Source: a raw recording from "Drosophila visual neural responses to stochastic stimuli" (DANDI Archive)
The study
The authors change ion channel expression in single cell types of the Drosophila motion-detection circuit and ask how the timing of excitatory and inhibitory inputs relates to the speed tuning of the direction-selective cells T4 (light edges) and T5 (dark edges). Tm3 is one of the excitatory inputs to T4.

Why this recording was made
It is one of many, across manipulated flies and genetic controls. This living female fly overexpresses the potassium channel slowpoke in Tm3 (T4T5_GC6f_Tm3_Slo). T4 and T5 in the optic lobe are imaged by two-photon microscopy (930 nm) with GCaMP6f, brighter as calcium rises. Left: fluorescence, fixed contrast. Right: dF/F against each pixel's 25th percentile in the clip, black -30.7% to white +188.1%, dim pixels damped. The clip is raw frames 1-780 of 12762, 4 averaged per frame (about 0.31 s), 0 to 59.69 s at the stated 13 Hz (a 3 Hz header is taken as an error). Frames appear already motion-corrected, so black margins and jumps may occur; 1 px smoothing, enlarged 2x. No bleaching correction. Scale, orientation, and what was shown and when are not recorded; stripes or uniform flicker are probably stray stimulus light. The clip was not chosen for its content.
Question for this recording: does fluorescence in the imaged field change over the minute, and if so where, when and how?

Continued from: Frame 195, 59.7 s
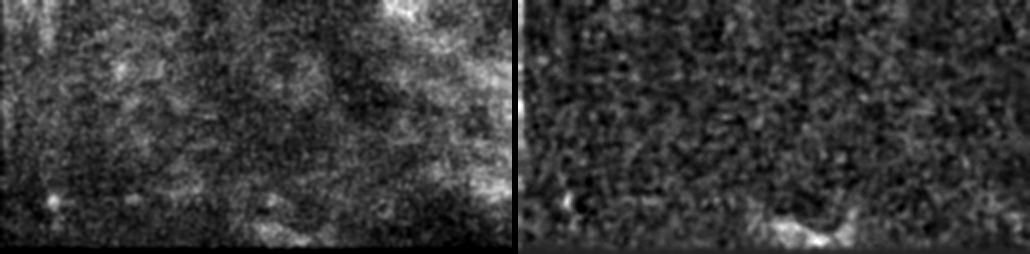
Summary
T4 and T5 compute motion direction by combining excitatory and inhibitory inputs that differ in timing and position, and GCaMP6f reports their calcium. From other work, Tm3 helps excite T4. Extra slowpoke should repolarize Tm3 sooner and probably shorten that drive.

Most T4 and T5 processes stayed near resting calcium throughout. From 11.7 to 14.2 s a compact group near the lower edge brightened, and successive neighbouring groups then lit up further from that edge, several at or above the dF/F ceiling. A second sequence, from 32.9 to about 34.8 s, ran roughly the opposite way through different processes and ended in a resident spot at the lower edge at 34.5 s. A third began at 59.7 s where the first had begun. Weaker signals appeared in one neurite near 24.3 s, and along the lower field at about 25–31 s and 50–53 s.

These are probably calcium responses to a shared visual stimulus. The tissue stayed in register during both complete sequences, the bright profiles matched structures visible at rest, and their fading suits GCaMP6f, which decays over about 200 ms (PMC6593119). Five other flies of the dataset, controls included, respond at nearly the same times.

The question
Yes: fluorescence changes in two ways. Locally and strongly, it rises at 11.7–14.2 s (12.6 s shows the active patch), 32.9–34.8 s (33.5 s shows the peak, 34.2 s the fading tail) and 59.7 s (onset only), in small clusters near the lower edge or in the neighbouring neuropil. At any site most of the signal lasts about 0.3–0.6 s; the first two sequences last about two seconds. Across the whole field, a small additive brightening of similar size in dim and bright tissue climbs from about 10 to 13 s, holds to about 20 s, falls by about 26 s, climbs again from 33 to 38 s, holds to about 45 s, falls, and rises again from about 58 s. This is probably stray display light, not calcium. A slight dimming of labelled tissue between the dim phases may be bleaching. The frames at 0.0 and 21.8 s show no local response. Clear brain displacements at 9.8, 41.8 and 57.2 s did not produce such events. The movie does not reveal the stimulus or slowpoke's effect.

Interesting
1. The two complete sequences advanced in roughly opposite directions at similar rates, with active areas that hardly overlapped. From other work, terminals preferring opposite directions lie in adjacent lobula plate layers (PMC5582866), so opposite motion could have driven two neighbouring layers. Confidence is high for the separate, opposed paths and moderate for the layers. Aligning the raw recording with the stimulus record and mapping directions pixel by pixel would test it.

2. The strong events came as the stray light was rising, and only weak signals came while it was falling or low. Light edges driving T4, with T5 poorly represented in this plane, would fit. Confidence is low. Other flies responded strongly at about 23–25 and 45–47.5 s, when this one was weak or silent, but a Mi1-driver control was also weak then, so slowpoke need not be the reason. Separate light and dark edges in several planes of each fly would test this.

3. Strong episodes began about 21 and 27 s apart, at times shared by slowpoke flies and controls. The timing therefore follows a common protocol rather than spontaneous activity or chance movement. I am confident of the shared timing, but not of any difference in size or speed between genotypes. Averaging responses to known edge speeds over many flies would show whether extra slowpoke in Tm3 shifts T4's tuning.

